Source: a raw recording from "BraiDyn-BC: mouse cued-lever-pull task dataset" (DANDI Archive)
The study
Water-restricted, head-fixed mice learn over 15 sessions to pull a lever with the right forelimb within 1 s of a tone and hold it for a water drop, while the whole dorsal cortex is imaged. The dataset links cortex-wide activity to behaviour during learning.

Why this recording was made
It is one of many sessions, not chosen for what it shows. It is training day 2 of male mouse VG1-GC#60 (VGluT1-Cre::Ai162, 110 days old), awake. GCaMP6s in excitatory neurons reports population calcium, not single cells, through the intact skull. Olfactory bulbs are at top, visual cortex at bottom, left hemisphere on the left. Left panel: blue-excited fluorescence, fixed contrast. Right panel: blue minus violet dF/F (reduces blood-flow signals; some remain on vessels), relative to each pixel's 25th percentile in this clip, -2.1% (black) to +13.0% (white). 199 frames, 0-59.4 s; each averages 9 raw frames (about 0.3 s), blurring faster events. No scale given. Tones (0.2 s): 3.9, 15.5, 27.2, 43.7, 50.4 s; water: 4.2, 15.9, 27.6, 50.8 s (none after 43.7 s). Lever pulls, some without a tone, start at 4.0, 9.7, 15.8, 21.4, 27.4, 28.0, 32.9, 37.9, 44.0, 50.7, 51.2, 56.3 s; licks were also logged.

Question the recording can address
Does activity across the dorsal cortex change around tones, pulls, licks and water, and if so where and when?

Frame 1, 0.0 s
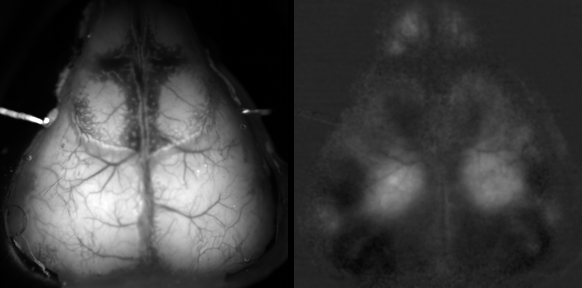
The dorsal cortex of an awake, head-fixed mouse is being filmed through the intact skull. Excitatory neurons there carry GCaMP6s, so rising fluorescence reports calcium entering as local populations fire; each patch pools the cell bodies, dendrites and axons of many neurons. From front to back lie the olfactory bulbs, frontal motor areas, somatosensory cortex and visual cortex, with retrosplenial cortex along the posterior midline. Thalamic input and corticocortical connections, including callosal ones, link these areas. Right forelimb pulls should engage left sensorimotor cortex most directly, while licking, arousal and whole-body movement can recruit both hemispheres. On day 2 of training, the recording asks how tone, pull, licking and water relate to this activity.

The cortex is already active 3.9 s before the first tone and before any listed pull. Two nearly mirror-image areas behind the frontal cortex stand well above their low reference level, probably the hindlimb and trunk somatosensory areas judging by position. The olfactory bulbs are modestly elevated, more so on the left, while lateral and posterior visual regions are low. Bilateral body-area activity suggests a posture shift or hindlimb movement, but none is shown. GCaMP6s decays slowly, so the firing may have begun before the clip.

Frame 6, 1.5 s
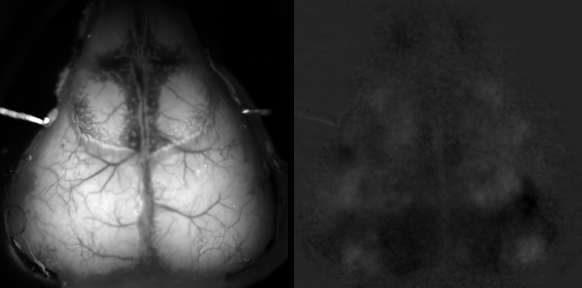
The hindlimb and trunk areas are falling quiet together: both patches shrink in amplitude without moving, losing most of their signal by 1.2 s. This smooth, matched decay fits a shared bout of firing that had ended or dropped sharply near the start of the clip, with calcium then being pumped out and unbinding from GCaMP6s. It supports the earlier suggestion that the activity began before filming. The olfactory bulbs also drop, the left showing a local dip by 0.3 s, perhaps as sniffing-related input changes.

As the body areas fade, small paired patches emerge in posterolateral visual cortex from about 0.6-0.9 s, clearer on the right by 1.5 s. By then the posterolateral edge of the right body area and parts of frontal cortex are also faintly raised. There is no tone or listed pull yet, and body movement averages less than half its session mean over the first 2 s, so a large movement is unlikely; the visual activity is probably spontaneous or tied to gaze, small facial movements or arousal. The dips along the lateral cortex may partly reflect incompletely corrected blood flow.

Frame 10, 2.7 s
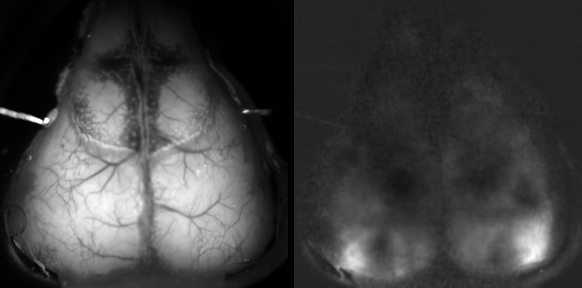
Visual cortex becomes the most active part of the dorsal cortex, and the two hemispheres join in sequence rather than exactly together. The left posterolateral focus strengthens first, by 1.8 s, while its right counterpart briefly weakens. By 2.1 s activity also occupies more medial left visual cortex. The right side then catches up, and its lateral focus is the stronger by 2.7 s. Each hemisphere has a strong lateral focus, probably lateral primary visual cortex and neighbouring higher visual areas, and a weaker medial zone. Callosal links, shared thalamic drive or a common arousal signal could recruit both sides, but the lag does not show which.

A faint band along right lateral somatosensory cortex, possibly whisker or face areas, peaks around 2.1 s and then weakens. The former body-area patches remain low. This precedes the 3.9 s tone and the first listed pull, so neither evoked it; spontaneous activity, eye movement or a visual input is possible.

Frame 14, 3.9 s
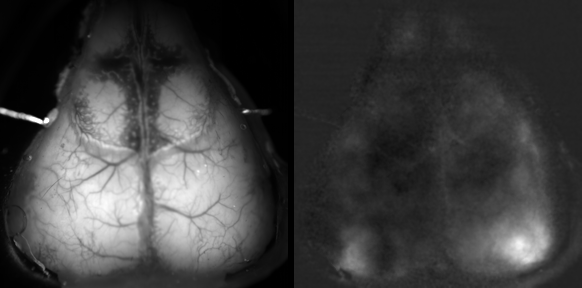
The visual event is dying away unevenly: left visual cortex quiets while the right stays active. Both lateral foci are strong at 3.0 s. The left medial zone then fades by about 3.3 s and the left focus dims steadily, whereas the right remains prominent and its peak moves slightly inward from the lateral edge. Calcium clearance alone should dim each patch in place, so the shifting right peak suggests continued firing in neighbouring visual populations, perhaps from ongoing visual input or a spontaneous wave.

Meanwhile, right lateral somatosensory cortex becomes active again, faintly at 3.6 s and more clearly at 3.9 s, with a weaker counterpart on the left. The olfactory bulbs also rise slightly. Whisking and sniffing could explain this pairing, but neither is shown. The rise starts before the tone, so the tone did not initiate it; the 3.9 s frame may overlap tone onset, but no distinct tone response is evident yet. Thin midline lines are probably residual vessel signal.

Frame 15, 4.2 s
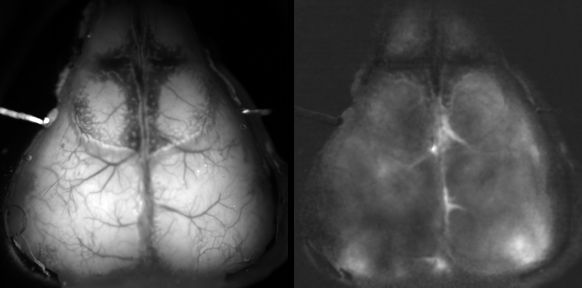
Much of the dorsal cortex brightens together within one 0.3 s frame, as the mouse hears the tone (3.9 s), starts its pull (4.0 s), begins licking (4.1 s) and reaches water delivery (4.2 s). Frontal and lateral somatosensory areas rise on both sides. A small focus also appears in left sensorimotor cortex, probably in or near the forelimb area, with no equally distinct partner on the right. That fits sensory feedback and motor drive from the right forelimb, although tone, arousal, pull and licking overlap too closely to separate. Water falls as this frame begins, so it cannot explain the faint rise just before it but could add to the rest. The right visual focus persists, but no longer dominates.

The strongest new signal follows the midline sinus and its tributary veins, so it is not neuronal firing. It appears faster than the usual blood-flow response to local firing, so movement or a pressure-driven shift in venous blood is likelier. Faint darkening of the wire beside the skull also suggests slight movement, so part of the widespread rise may be artefact.

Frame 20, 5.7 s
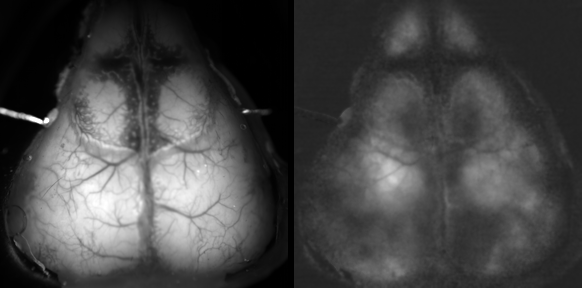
The sensorimotor response lasts as long as the mouse holds the lever (4.0-5.3 s), settling into the limb and body areas of both hemispheres. The left focus strengthens by 4.5 s, probably in forelimb cortex, and then spreads backward and toward the midline into likely hindlimb and trunk cortex. A rounder, weaker right partner becomes clear by 4.8 s. Both limb/body patches peak at 5.4 s, as the lever is released, and then fall, so they probably follow holding and letting go rather than pull onset alone. The left lead fits a right-forelimb pull; body movement above the session mean suggests that postural bracing recruits the right. As the venous signal fades, these patches persist or grow, so they are mostly neuronal, although slow GCaMP6s decay prolongs them.

Frontal and lateral cortex stay raised to about 5.1 s, then weaken, alongside the end of licking (4.1-5.0 s), so orofacial and forelimb contributions cannot be separated. The right visual focus fades steadily, ending the pre-tone event. The olfactory bulbs dip at 4.5-4.8 s and then climb to 5.7 s, perhaps through renewed sniffing after the water arrives.

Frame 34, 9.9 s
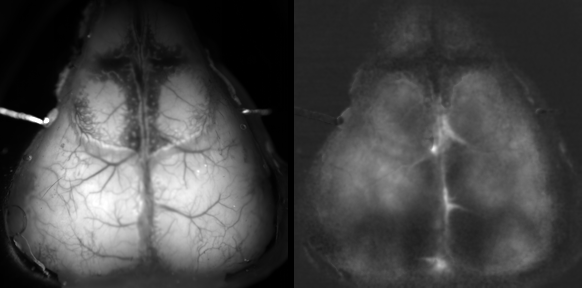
The cortex settles after the rewarded pull, turns to visual activity, then is broadly re-engaged by a pull without a tone. Limb and body areas fade almost completely by 7.2 s, consistent with firing ending and GCaMP6s calcium clearing. The olfactory bulbs stay high to 6.3 s before falling. Narrow frontolateral bands remain on both sides at 7.2 s, perhaps orofacial or whisker cortex; spout licking ended at 5.0 s, so whisking, chewing or swallowing is likelier than licking.

Visual cortex dips bilaterally at 7.2 s, through reduced firing or residual blood-flow signal. By 7.8 s paired lateral foci appear, resembling the pre-tone event; they persist to 9.3 s, broader on the right. Their return without a tone or listed pull favours a recurring spontaneous, gaze-related or arousal-related state.

With the pull at 9.7 s, left limb/body cortex and the sinus signal begin to rise, and by 9.9 s frontal and somatosensory cortex are widely active, slightly more in left limb/body cortex. Neither tone nor water is needed for this pattern. Licking also starts at 9.7 s, so forelimb movement, orofacial movement and arousal remain joint candidates, and part may still be artefact.

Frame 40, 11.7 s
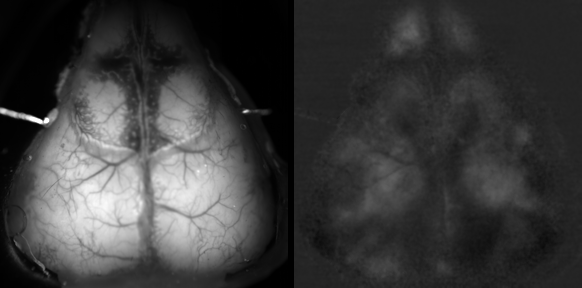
Sensorimotor cortex sustains its response while the lever is held without a tone (9.7-10.6 s), then quiets region by region. As the sinus signal drops by 10.2 s, frontal, lateral somatosensory and limb/body cortex keep brightening to about 10.5-10.8 s. Branching veins stand out as dark lines against this tissue, so most of the lasting signal is probably neuronal. Left limb/body cortex leads and stays slightly stronger until the right nearly matches it by 10.8-11.1 s, again fitting a right-forelimb pull plus bilateral postural activity. Limb/body cortex peaks at 10.8 s, just after release, and a brief, weaker sinus return then fits the release movement.

Frontal and lateral areas then dim fastest, leaving paired limb/body patches at 11.7 s; prolonged firing there or slow GCaMP6s decay could explain this. The right lateral visual focus fades while a small posterior left visual patch persists.

The olfactory bulbs instead rise from 10.5 s, left more strongly, perhaps through sniffing. Licking (9.7-10.6 s) brought no water, so the earlier post-pull bulb rise need not depend on reward.

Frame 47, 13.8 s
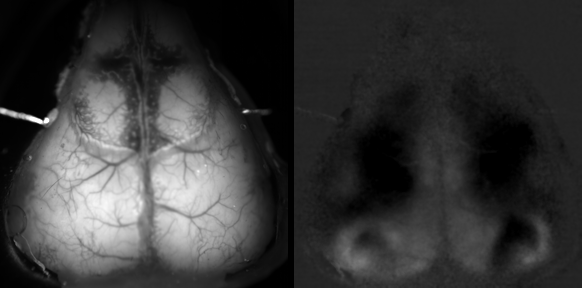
Activity shifts from body-sensing cortex to visual cortex, with no tone, listed pull or water to account for it. The limb/body areas first keep fading, then re-ignite by 12.3 s as compact paired patches, stronger on the left. Decay alone cannot do this, so they probably fire again, perhaps during a small hindlimb or trunk adjustment, although body movement averages below its session mean from 12 to 14 s. The olfactory bulbs subside.

Posterolateral visual cortex rises from 12.6 s and peaks around 13.5 s, at a strength similar to or slightly below the visual event before the first tone but above the one at 8.4 s. Active tissue curves around a weaker core, especially on the right, suggesting that only parts of the visual map or its neighbouring areas are engaged. Medial visual and probably retrosplenial cortex join by 13.5 s.

By 13.8 s visual cortex weakens and sensorimotor cortex falls well below its reference on both sides, while the midline band stays relatively raised. Reduced firing during quiet rest could explain this, but the dips are deep and fast enough that residual blood-flow signal may contribute.

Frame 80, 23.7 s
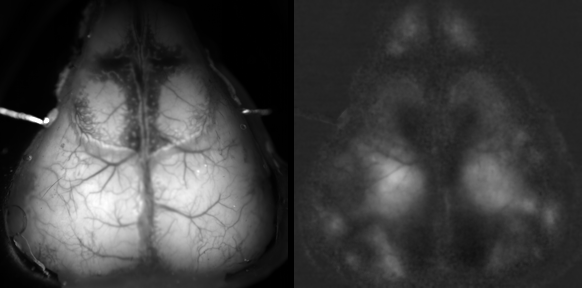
Sensorimotor cortex goes from a deep dip to a rewarded pull, quiets, and is then re-engaged strongly by a pull without a tone. It stays below reference to about 15.3 s while visual cortex reactivates and paired strips beside the midline, probably retrosplenial, strengthen. These are already rising at 14.7-15.0 s, before the tone at 15.5 s. After the pull (15.8-17.0 s) frontal and somatosensory cortex brighten by 15.9 s, left forelimb cortex first. The limb/body patches peak at 17.1 s, as the lever is released, the right slightly stronger. The bulbs follow by 17.4 s. The patches then shrink to small foci, the left still faint at 21.0 s, perhaps through slow GCaMP6s decay or low-level firing. Paired visual foci return by 19.5 s without a nearby tone or pull; the left outlasts the right.

After the 21.4 s pull, frontal, somatosensory and bulb signals rise by 21.6 s with the sinus signal. Left limb/body cortex climbs well above the right, peaking at 22.5-23.1 s around release (22.9 s), when most of the sinus signal has gone. This left-biased climb through the hold supports sustained contralateral limb firing. By 23.7 s frontal cortex has quieted, while the limb/body patches fade more slowly and small posterolateral foci persist on both sides.

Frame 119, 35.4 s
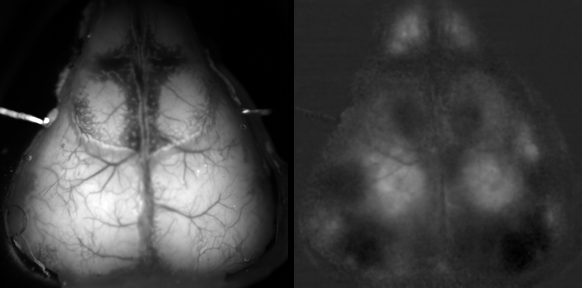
Sensorimotor cortex responds to a rewarded double pull, falls into a deep dip as visual cortex surges, then engages with a strong left bias around a pull without a tone. After the 27.2 s tone, pulls at 27.4 and 28.0-28.8 s bring frontal, lateral and sinus signals by 27.6 s, with left posterior visual cortex also raised. Limb/body cortex keeps climbing and peaks at 28.8 s, at release, about equally on both sides, so left bias is not a fixed property of every pull. It largely quiets by 30.3 s. Posterior visual cortex then surges around weaker cores, peaking at 30.9 s, while sensorimotor cortex drops to its lowest at 30.9-31.2 s. By 31.8 s sensorimotor cortex recovers and the visual cores darken instead. These swings seem fast for GCaMP6s decay alone, so residual blood-flow signal probably adds to reduced firing.

After the 32.9 s pull, frontal and somatosensory cortex rise with the sinus signal by 33.0 s. Left limb/body cortex then climbs sharply, peaking at 34.2-34.5 s around release (34.4 s), supporting contralateral forelimb drive or feedback; the right follows more weakly and the two are closer as they fade by 35.4 s. Bulb activity strengthens by 34.8 s, without water, perhaps through sniffing. Visual cortex changes much less, so the broad activation does not engage all areas equally.

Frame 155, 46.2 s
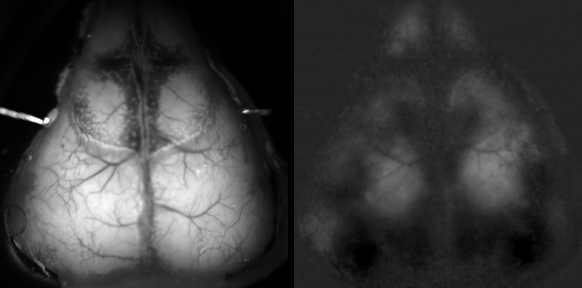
Sensorimotor cortex responds strongly to two more pulls that earn no water, one without a tone and one after it, so reward is not needed. Around the 37.9-39.1 s pull, limb/body cortex rises almost equally on both sides, peaking at 39.0-39.3 s as the lever is released, then fades by 41.1 s. Visual cortex then rises, first more broadly on the right. By 42.9-43.2 s it peaks with the left lateral focus strongest, and by 43.5 s limb/body cortex has dropped deeply below reference. This visual event precedes the 43.7 s tone and is already waning by 43.5 s, before the 44.0 s pull. By 44.1 s it has collapsed, too fast for GCaMP6s decay alone, so blood-flow or movement artefact probably contributes.

After the 44.0 s pull, the sinus signal returns and frontal and somatosensory cortex rise on both sides. Limb/body cortex keeps climbing as the sinus signal clears, peaking at 45.3-45.6 s around release (45.5 s), then dims by 46.2 s. The right matches or slightly exceeds the left while body movement from 44 to 46 s is more than twice its session mean, so bilateral posture or arousal probably dominates here. The mouse licks from 44.0 to 45.0 s although no water comes. The bulbs, low before the tone, recover late, perhaps through sniffing.

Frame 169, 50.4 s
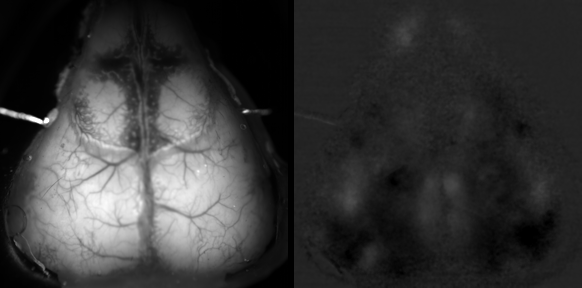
Sensorimotor cortex disengages after the unrewarded trial, and a weaker medial network emerges before the next tone. The limb/body patches lose most of their signal by 46.8 s, with no late resurgence after the omitted water. Only a small right focus lingers, to about 48.9 s. The olfactory bulbs fall too, the left dipping below reference before recovering by 50.4 s, perhaps as sniffing changes.

Posterolateral visual cortex flares at 48.3 s, left more strongly, then wanes. From 48.9 s paired strips beside the midline strengthen, clearest at 49.8-50.1 s, with a weak medial frontal rise and a left lateral focus, probably lateral somatosensory cortex; its right partner is clearer by 50.4 s. The strips flank the sinus rather than follow it, so retrosplenial firing is likelier than venous signal, although they rise by only about 1%. In rodents, retrosplenial and cingulate cortex belong to a default-mode-like network (PMC9931216), and body movement is low at about half its session mean, so this may be a quiet internal state. It precedes the 50.4 s tone, to which no distinct response is evident yet.

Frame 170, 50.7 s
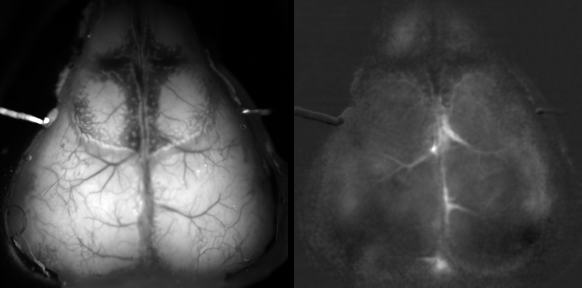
Sensorimotor cortex is being recruited again as the mouse starts the pull listed at 50.7 s, shortly after the 50.4 s tone. Frontal and lateral somatosensory cortex rise on both sides within one frame. A faint focus also appears in left sensorimotor cortex, probably in or near the forelimb area, without an equally distinct right partner, but it lies between brightened vein branches and is weaker than at the opening of the 3.9 s trial, so vessel signal may add to it. Forelimb drive or feedback could explain it, but tone, pull, licking (from 50.7 s) and arousal overlap. Water at 50.8 s falls inside this frame, so timing alone does not exclude it; earlier pulls without water opened in a similar way, which shows it is not needed.

The sinus and its tributaries dominate, as at earlier pulls, so movement or shifting venous blood probably contributes to the broad rise.

The paired retrosplenial strips lose their distinctness as surrounding cortex brightens, so the quiet medial state may be giving way to action, or may simply be masked. Lateral somatosensory foci persist, the bulbs rise, left more strongly, and right posterolateral visual cortex stays low, so recruitment is not uniform.

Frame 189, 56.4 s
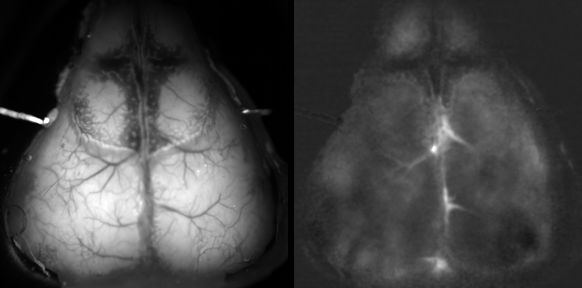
Sensorimotor cortex completes its response to the rewarded trial, gives way to visual cortex, then is re-engaged by another pull. By 51.6 s, during the second pull (51.2-52.2 s), limb/body cortex is strongly active, left more than right, and frontal activity curves around a quieter medial core. The patches peak at 52.2 s, as the lever is released, and stay strong at 52.5 s, when the sinus signal has gone, supporting real firing through the hold. The right matches or exceeds the left as both fade from 52.8 to 53.4 s. The bulbs, low at 51.6 s, peak late, near 53.1 s, after licking has ended (51.5 s), perhaps through sniffing.

Most areas are quiet by 54.6 s as visual cortex rises, right first at 54.0-54.3 s. By 55.5 s it is very active on the left, with a curved right partner and weak paramedian strips; sensorimotor cortex falls clearly below reference only at 55.8 s, resembling the earlier quiet states. No tone or listed pull explains this.

At 56.4 s, just after the 56.3 s pull without a tone, broad activity and the sinus signal return. Visual signal collapses too fast for GCaMP6s decay alone, and begins to fall before the pull, so blood-flow or movement artefact probably contributes.

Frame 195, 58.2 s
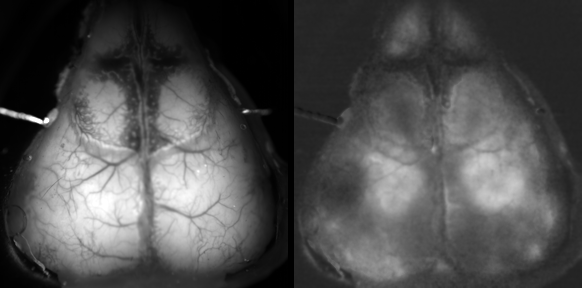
Sensorimotor cortex runs through its response to a long pull made without tone or water (56.3-58.5 s), strengthening the case that movement or accompanying arousal is sufficient. Left limb cortex leads at 56.7-57.3 s, with a compact focus at its anterolateral edge, probably forelimb cortex. Frontal and lateral somatosensory areas also rise on both sides, peaking at 57.3 s as licking ends (57.0 s) and the sinus signal halves. The right limb/body area then catches up by 57.6 s and exceeds the left by 57.9-58.2 s. The early left bias fits right-forelimb drive or feedback; continued growth on both sides while the lever is still held suggests further firing, and the growing right share probably reflects bilateral posture or trunk movement.

By 58.2 s frontal cortex has dimmed, especially on the left, and left lateral somatosensory cortex has sunk, while limb/body cortex stays strong. The bulbs dip at 57.0-57.3 s, then recover, left more strongly, perhaps through sniffing. Medial posterior cortex, low during the rise, recovers as left posterior visual cortex reactivates, so visual activity can return before limb/body cortex quiets.

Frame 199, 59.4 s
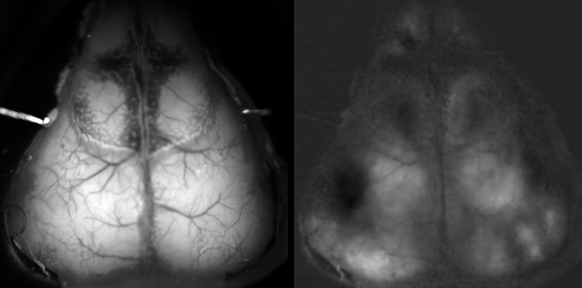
Sensorimotor cortex winds down once the last pull ends at 58.5 s, while visual cortex stays active, repeating the sequence seen after earlier pulls. The right limb/body area peaks at 58.5 s, gaining most at its posterolateral edge, and the left peaks at 58.5-58.8 s. Both sides then dim in place to 59.4 s, as expected when firing drops and GCaMP6s calcium clears. Left posterior visual cortex strengthens to 58.5-58.8 s before easing, while its right counterpart breaks into several posterolateral foci, probably separate parts of lateral visual areas. It rises during the pull, so it is not confined to quiet intervals.

Left lateral somatosensory cortex, probably whisker or face cortex, sinks far below reference, with a weaker right dip. Less whisking could contribute, but such depth suggests residual blood-flow signal too. The bulbs also quiet. Body movement from 58 s on is about twice its session mean.

Across the movie, sensorimotor cortex follows pulls with or without tone or water and falls after the lever is let go, whereas visual activity mostly recurs between them. Tone and lick effects remain unseparated from movement and arousal.

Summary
Dorsal cortex moves between sensorimotor engagement around pulls and visual activity mostly between them. Limb/body cortex was active at 0.0 s, then quieted as paired visual foci rose (1.5-3.9 s). At the first tone and pull, frontal and somatosensory cortex rose on both sides by 4.2 s. Limb/body cortex then kept climbing until the lever was released and faded over the next 1-2 s, prolonged by slow GCaMP6s decay.

All ten pull bouts repeat this. Limb/body cortex peaks within about 0.3 s of release in every bout, whether the lever is let go 0.9 or 2.2 s after the bout begins. The strongest peaks, near 22.8 and 34.2 s, followed pulls without tones. The left side often led, fitting right-forelimb drive or feedback; the right joined, probably through posture or trunk movement. The olfactory bulbs usually peaked after release. Between bouts, visual cortex rose repeatedly, and four surges (about 13.5, 30.9, 43 and 55.5 s) came with sensorimotor cortex falling below reference. The final response was fading at 59.4 s as visual cortex stayed active.

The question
Partly. Activity clearly changes around pulls: frontal, lateral somatosensory and limb cortex rise within about 0.3 s, frontal cortex mostly peaks 0.4-1.3 s after onset, and limb/body cortex peaks at release. Over 2 s bins, limb/body signal follows the load-sensor measure of body movement (r about 0.8), while lateral visual signal does not (r about 0). Responses without a tone (9.7, 21.4, 32.9, 37.9, 56.3 s) or without water (these and 44.0 s) show that neither is required.

No separate tone response can be isolated here, because pulls follow within 0.1-0.3 s. In another mouse of the dataset that ignored ten tones, no consistent response stood out, and one missed tone in this mouse six days later brought no broad rise. Licks start within 0.3 s of every pull bout, rewarded or not, so lick and pull effects are confounded; in this mouse's rest recording, limb cortex also rose around lever movements without licks. Water has no clear signature. Movement artefact and vessel signal contaminate onsets, and the sinus signal lasts through much of each hold. One early session cannot show learning.

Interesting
1. Visual surges end in deep sensorimotor dips about 0.5-2 s before four of the ten bouts (dips at 13.8-14.4, 31.2, 43.5 and 55.8 s). Other visual surges bring no dip, and the overall visual-sensorimotor correlation is weak, so this is a recurring state, not a general opposition. In other mice, motor cortex is inhibited from about 5 s before self-initiated pulls (PMC9671502). The dips are certain; their neuronal origin is not, given possible blood-flow residue. Test with pupil and face video, and a calcium-insensitive fluorophore.

2. Pull bouts recur every 5.0-6.7 s, although tones are irregularly spaced. The mouse may pull at its own pace, or task timing may impose the rhythm: in the mouse that never pulled, tones came every 5.2-5.9 s, so this mouse may have learned the waiting time and pulled just before many tones were due. The regularity is clear, the cause uncertain. Test across sessions against shuffled tone times and the task's timing rules.

3. Limb/body responses vary in side with body movement: left-dominant after 21.4 and 32.9 s, when the load sensor read about average, but right-matched or right-dominant near 45.6 and 58 s, when it read about twice average. Across the ten bouts the left-minus-right difference falls as movement grows (r about -0.8). Whole-body bracing probably recruits the right hemisphere on top of a contralateral forelimb signal. Confidence is moderate, since movement is known only in 2 s bins. Test by regressing activity on lever trajectory and body video, with atlas alignment.

